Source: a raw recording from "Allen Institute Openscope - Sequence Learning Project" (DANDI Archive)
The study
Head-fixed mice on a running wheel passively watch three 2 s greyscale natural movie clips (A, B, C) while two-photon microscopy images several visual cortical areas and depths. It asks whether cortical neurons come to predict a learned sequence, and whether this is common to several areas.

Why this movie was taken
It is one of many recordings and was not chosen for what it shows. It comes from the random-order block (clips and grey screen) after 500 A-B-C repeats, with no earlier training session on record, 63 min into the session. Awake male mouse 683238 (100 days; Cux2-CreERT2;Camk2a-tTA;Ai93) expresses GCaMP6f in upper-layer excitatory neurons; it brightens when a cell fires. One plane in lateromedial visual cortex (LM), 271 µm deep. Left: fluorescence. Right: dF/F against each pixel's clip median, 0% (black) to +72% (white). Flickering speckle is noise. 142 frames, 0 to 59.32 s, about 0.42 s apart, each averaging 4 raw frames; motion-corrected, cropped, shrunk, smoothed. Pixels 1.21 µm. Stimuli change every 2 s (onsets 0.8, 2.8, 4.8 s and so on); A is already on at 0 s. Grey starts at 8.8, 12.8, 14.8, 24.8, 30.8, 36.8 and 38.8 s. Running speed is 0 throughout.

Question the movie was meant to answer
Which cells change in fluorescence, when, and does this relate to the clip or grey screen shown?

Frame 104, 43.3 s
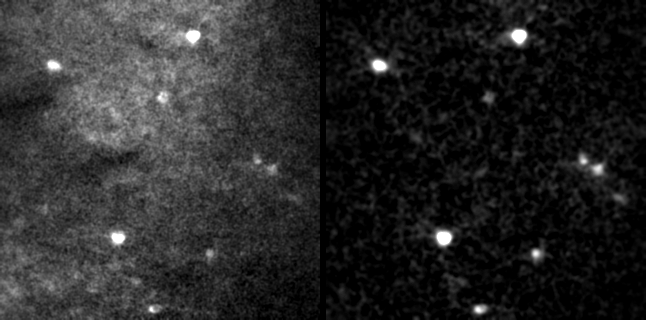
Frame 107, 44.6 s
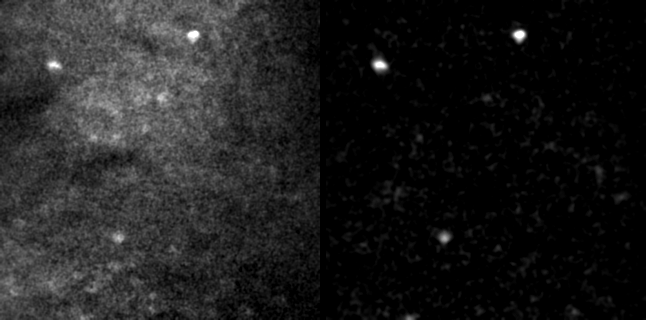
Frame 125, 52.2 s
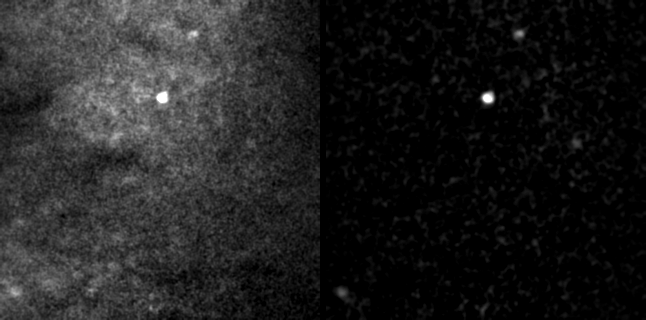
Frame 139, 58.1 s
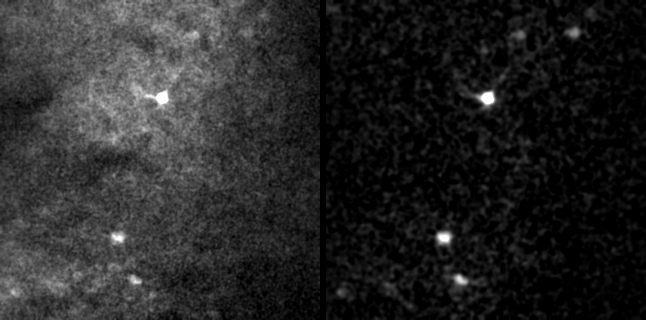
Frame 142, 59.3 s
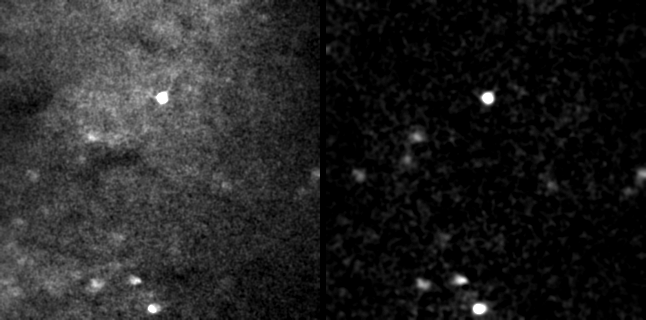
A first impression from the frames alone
The trio fires late in every B that follows A, and in neither B that follows C or grey. From the stimulus order in the notes, the B clips at 44.8, 52.8 and 56.8 s each followed A, the trained A-to-B transition. The B at 18.8 s followed C and the B at 26.8 s followed grey. The trio is active 1.3 to 1.9 s into the first three (46.3, 54.3 to 54.7, 58.1 s; one cell weak at 46.3 s) and not in the other two. The notes treated this as a late feature of B; sequence context predicts the same split. Inference: after 500 A-B-C repeats, late-B firing could depend on the preceding A, or anticipate C. The confound is serious: the upper-central cell is first seen at 33.7 s, so both 'wrong-context' B clips fall before it became active. The trio was also coactive in A (35.8 s) and grey (39.1 s).

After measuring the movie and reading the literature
Late clip-B firing does not need A first
Three visual-cortex cells fired late in clip B only when B followed the trained clip A, but the other two Bs fell while the cells were silent to everything, and next day one of the three fired late in six of eight Bs, none of which followed A.

The test that would decide this could not be run: no movie here shows these cells, while excitable, in B both with and without A before it. What follows is narrower.

The question is whether three cells in mouse area LM fire late in clip B because the animal has learned that B follows A. The first reader's description is accurate: all three brighten late in 3 of 3 Bs that followed A and in 0 of 2 others, and of 97 detected cells only these three do. The upper cell was already bright before one of those Bs.

The inference fails on timing. Before 32.8 s the trio is silent through 17 of 17 stimuli, five of which followed A. Afterwards they are bright in about a third to half of frames, in A and grey as well as B. More cells are active in that period, with shifts of 0.4 pixels or less and no clear focus change. Both "wrong-context" Bs sample the silent period. With five Bs, order alone gives this split one time in ten.

The next day's movie of the same field (registration 0.93) has eight Bs, none after A. The lowest cell brightens late in six: two after C, two after B, two after grey. The same rule finds 1 of 6 A, 1 of 5 C and 1 of 10 grey trials. Permutation corrected for the choice of time window gives p=0.011 before 32 s and 0.036 overall. The spots sit on the cell and show in the raw picture. So, for this one cell, late-B firing did not need A.

Several results limit that. Two of the eight Bs gave nothing. Nine of 80 cells in that field reach p<=0.05 by the same test, so the result counts only because the cell was named in advance. The other lower cell fires late in 3 of 8 Bs but also 2 of 5 Cs, and is not B-specific overall (p=0.58). The upper cell is silent. On the first day, B timing is strong in the chosen cells (p=0.003) but only p=0.056 when cells are not chosen. Two other mice gave no matching cell, without a positive control.

Seen: the split, the silence, and one cell's late-B firing without A. Inferred: tuning to late B scaled by slow excitability. Untested: what caused the switch at 33 s.

No paper on this dataset was found. Movie episodes fixed in time with unstable gain are established in V1 (PMC8397750), so little here is new.

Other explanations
1. A-gated or C-anticipating late-B response: about 7%. For: 3 of 3 against 0 of 2 Bs on day 100. Against: 17 of 17 stimuli silent before 33 s; L2 fires late in 6 of 8 Bs after grey, C or B next day.
2. Slow ensemble state alone, B timing coincidental: about 20%, more for L1 and U. For: trio correlations 0.65-0.72, bursts in A and grey, active cells rising from 2.8 to 5.5 to 7.8 over 25-40 s, population test p=0.056, L1 not B-specific over day 101. Against: shared latency, and L2's same latency next day.
3. Focus, motion or processing artefact at 33 s: about 3%. Against: shifts of 0.4 px or less, no clear template break, L1/L2 resting contrast overlapping before and after (1.08 vs 1.09-1.13; 1.17 vs 1.16-1.21); U is higher afterwards (1.15 vs 1.19-1.26), consistent with slow calcium decay but not proof. The dF/F panel's median baseline could not make it: I used the fluorescence panel. Four-frame averaging blurs timing to 0.42 s but cannot create a 33 s silence. The 59 s excerpt does create the split, by holding five Bs in one order.
4. Neighbour bleed: unlikely; L1 and L2 correlate 0.2 or less with neighbours tested, and ROI size does not matter for L2.

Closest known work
Nearest: PMC8397750 (passages opened): mouse V1 L2/3 cells answer a repeated natural movie in sparse episodes fixed in time but unstable in gain across weeks. Same: firing at a fixed moment of a clip with changing strength. Differs: V1, GCaMP6s, gain followed over weeks; here LM and within a minute. Left as new: nothing claimed beyond one cell in another area.
PMC10849505 (passages opened): passive ABCD gratings, V1 L2/3; elevated activity at omitted elements, little evidence of ordinal prediction error. Differs: gratings; no A-gated late-B cell in the passages read.
PMC12803279 (passages opened): global predictability shapes V1 responses within <10 repeats. Differs: oddball gratings; shows context effects are possible, not this one.
PMC8376248 (passages opened): stable and transient visual-cortex ensembles; fewer than half of neurons active across any two sessions. Relevant to U's silence next day.
PMC9981605 (not opened, abstract): expectation violations raise gain in V1.

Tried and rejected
Day 108 (rec_16014908): field matching failed (global r 0.60, local r 0.19-0.27, inconsistent shifts); its flat traces are not evidence. Other mice: rec_16015744 (4 A>B, 5 other B, 47 cells) and rec_16015378 (2 A>B, 9 other B, 115 cells): 0 cells fire in all A>B and no other B, but 0 late-B cells were found either, so this null has no positive control in those movies. L1 day 101: late-minus-early p=0.066 overall, phase-maximum 0.02 early and 0.58 overall; withdrawn as support for B tuning. L1 was missed by the automatic detector on day 101 (nearest detection 14 px away), though a bright soma is visible at the predicted place. Ordered-block movie not opened: different mouse, area and running state.

